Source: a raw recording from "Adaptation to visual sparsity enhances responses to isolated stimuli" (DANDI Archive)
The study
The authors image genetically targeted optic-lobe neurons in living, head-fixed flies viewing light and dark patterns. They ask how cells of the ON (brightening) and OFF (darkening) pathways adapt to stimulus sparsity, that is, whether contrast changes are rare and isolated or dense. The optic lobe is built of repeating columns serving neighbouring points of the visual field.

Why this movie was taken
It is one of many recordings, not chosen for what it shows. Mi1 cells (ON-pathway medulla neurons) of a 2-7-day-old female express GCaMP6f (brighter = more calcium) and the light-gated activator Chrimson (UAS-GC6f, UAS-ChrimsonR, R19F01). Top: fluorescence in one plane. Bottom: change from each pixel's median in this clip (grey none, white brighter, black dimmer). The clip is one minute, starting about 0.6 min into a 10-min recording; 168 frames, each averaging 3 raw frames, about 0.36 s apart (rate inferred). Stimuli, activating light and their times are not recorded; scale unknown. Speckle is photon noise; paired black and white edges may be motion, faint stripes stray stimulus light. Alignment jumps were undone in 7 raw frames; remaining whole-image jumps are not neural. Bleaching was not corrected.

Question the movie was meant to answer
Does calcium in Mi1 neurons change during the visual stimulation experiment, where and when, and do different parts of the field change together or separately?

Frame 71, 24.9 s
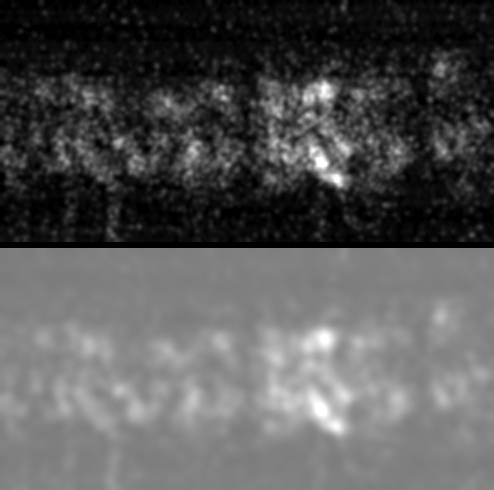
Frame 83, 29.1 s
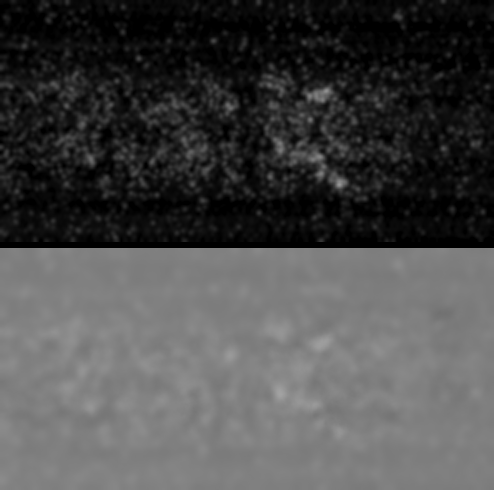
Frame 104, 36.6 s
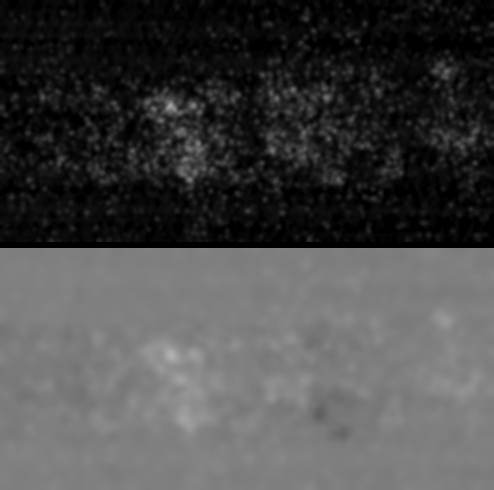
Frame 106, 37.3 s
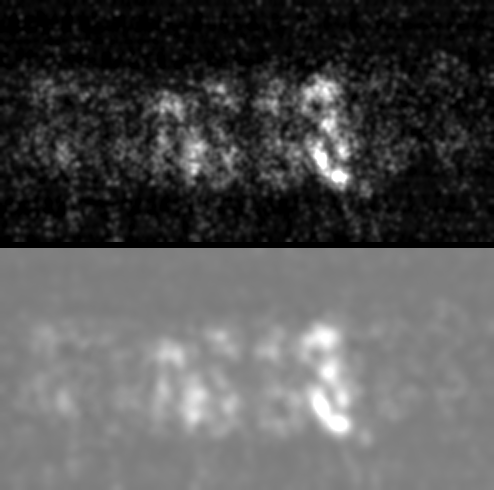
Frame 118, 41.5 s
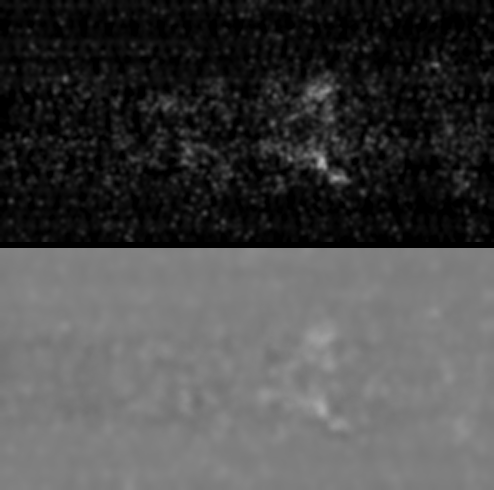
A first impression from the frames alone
Stray-light bands recur about every 12 s, a possible hidden light clock separate from the 39 s repeat. Sharp-edged horizontal lifts that include background are recorded at 21.7 s (my note) and visible at 33.7 and 45.4 s and, less certainly, 57.5 s. These are frames 62, 96, 129 and 163, so the spacing is 34, 33 and 34 frames. They are not calcium, but they may time an unrecorded light, either the display or the Chrimson light. Middle and right-neighbour arbors are weakly active in the band frame at 33.7 s, a sweep begins with the band at 45.4 s, and the unmatched right-neighbour response comes one frame after the 57.5 s band. The 21.7 s band has no clear sequel. A link to Mi1 activity is therefore only a guess.

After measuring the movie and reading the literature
Stray-light bands follow the stimulus programme, not a clock
Brief stripes of stray light in this fly-brain movie are real, but they fall on roughly 3-second steps of the repeating visual programme, also occur in a fly without the light-gated activator, and are more likely the display changing pattern than a hidden 12-second light acting on the neurons.

What cannot be tested comes first: there is no stimulus log or display recording, and the study's paper could not be found, so the source of these bands is inferred.

Mi1 cells relay brightening to the fly's ON motion pathway. Any trace of stimulus light would help to interpret their calcium in a file without timing. The first reader saw light bands in four frames and proposed a 12 s clock independent of the 39 s repeat in Mi1 activity, perhaps the Chrimson light.

The bands are real: 4 of 4 named, plus three missed. Measured in background pixels only, frames 19, 36, 62, 95-96, 129, 146 and 163 stand apart (z 6.9-9.8; next 2.9; a check, seen). They cross empty tissue with straight edges, so they are light reaching the detector for less than a scan, not calcium. Frame averaging and background subtraction alter their timing precision and level but would not create them.

The 12 s clock is not real. The band it predicts at 28-29 is absent. All seven bands instead fall within 0.08 cycle of a 3 s grid (p = 0.0004; 0.003 or 0.04 under stricter nulls), although most grid points have no band. Nor are they separate from the 39 s repeat: 19 recurs at 129 and 36 at 146, at the lag at which Mi1 activity repeats (r = 0.96). The third pair, 53 and 163, fails, in a frame spoiled by an alignment jump.

Other movies show bands in 3 of 5, at 15 s spacing, never 12 s. Times from one Chrimson fly predict those in another (p = 0.024), and these predict row steps in a fly without Chrimson (p = 0.036-0.042; a check, seen). Two more flies without Chrimson gave no significant result; bright calcium hides weak light there, and one shows a band by eye. Mi1 activity in the main movie matches both of those flies at nearly the expected offset (r = 0.84, 0.83), so its responses need no Chrimson light.

Do bands act on Mi1? Strong responses follow bands 19 and 129, little follows 36, and equally strong responses begin without bands at 44, 70, 104 and 154. Small rises after 62, 96 and 146 could be weak stimuli. Of 12 large rises, 9 lie near the grid, which is not significant.

I put display or timing-marker light at programme steps at about 85%. Stimulus-light artefacts in fly two-photon imaging are known (PMC7515906). What remains is a practical point: leaked light may partly restore missing stimulus times.

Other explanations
1) Chrimson activating light: about 7%. For: three Chrimson movies give the clearest bands, and two of three non-Chrimson movies give no significant bands. Against: rec_16123844, without Chrimson, shows them at the shared times, and dim samples with fine contrast explain why Chrimson movies are clearest. The Mi1 time course also matches two non-Chrimson flies on the shared raw-frame clock (r = 0.84, offset 106; r = 0.83, offset 105; expected 106.7), so the responses need no Chrimson light. The same lamp protocol could still have been run on controls; this is not excluded.
2) Independent 12 s clock: about 1%. Against: three extra bands, none at 28-29, poor fit, 15 s spacing in other movies.
3) Scanner, detector or registration fault: about 6%. For: alignment jumps exist, including at frame 53 where a band was expected. Against: straight edges across the full width, programme timing shared across flies.
4) Calcium: under 1%; bands cross empty background.
5) Bands act on Mi1: not shown. ROI change (six frames after minus six before) is 12.3 (band 19), 0.1 (36), 0.9 (62), 2.4 (96), 11.2 (129), 1.4 (146); frame 163 is too near the end. Bandless grid points 44, 70, 104, 154 give 12.5, 14.0, 11.5, 11.1 and 11, 28, 78, 87, 112, 121, 138 give -3.0 to -9.8. All six bands have a rise of some size, so a weak effect or weak stimulus is possible.

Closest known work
Nearest: PMC7515906 (passages opened), two-photon imaging in Drosophila with visual stimulation: stimulus light within the microscope's detection range produces an artefact in the image. Same: the kind of artefact. Differs: no bands tied to epoch changes in the passages read. PMC6783264 (passages opened): LightCrafter stimulator; stimulus light must be kept from the photomultipliers. Same: mechanism; differs: nothing on transitions. PMC13211874 (passages opened): fly motion-vision imaging with a synchronised LightCrafter; no band artefact in the passages read. Left as new: only the practical point that these files' leaked light may help to recover some stimulus times.

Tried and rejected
First detectors (row floor, temporal median) were dominated by calcium; the background-pixel score recovers every band seen by eye in the main movie. Other 3 s grid points in main (around 11, 28, 45, 53, 70, 79, 87, 104, 113, 121, 138, 155): none above z 2.9. Row-step tests in rec_16123876 and rec_16123779 were not significant. Alignment of Mi1 rises to the grid: 9 of 12, not significant. A band-triggered Mi1 effect beyond the 39 s repeat cannot be isolated, because the bands repeat with it. The raw 10-min file was not available.

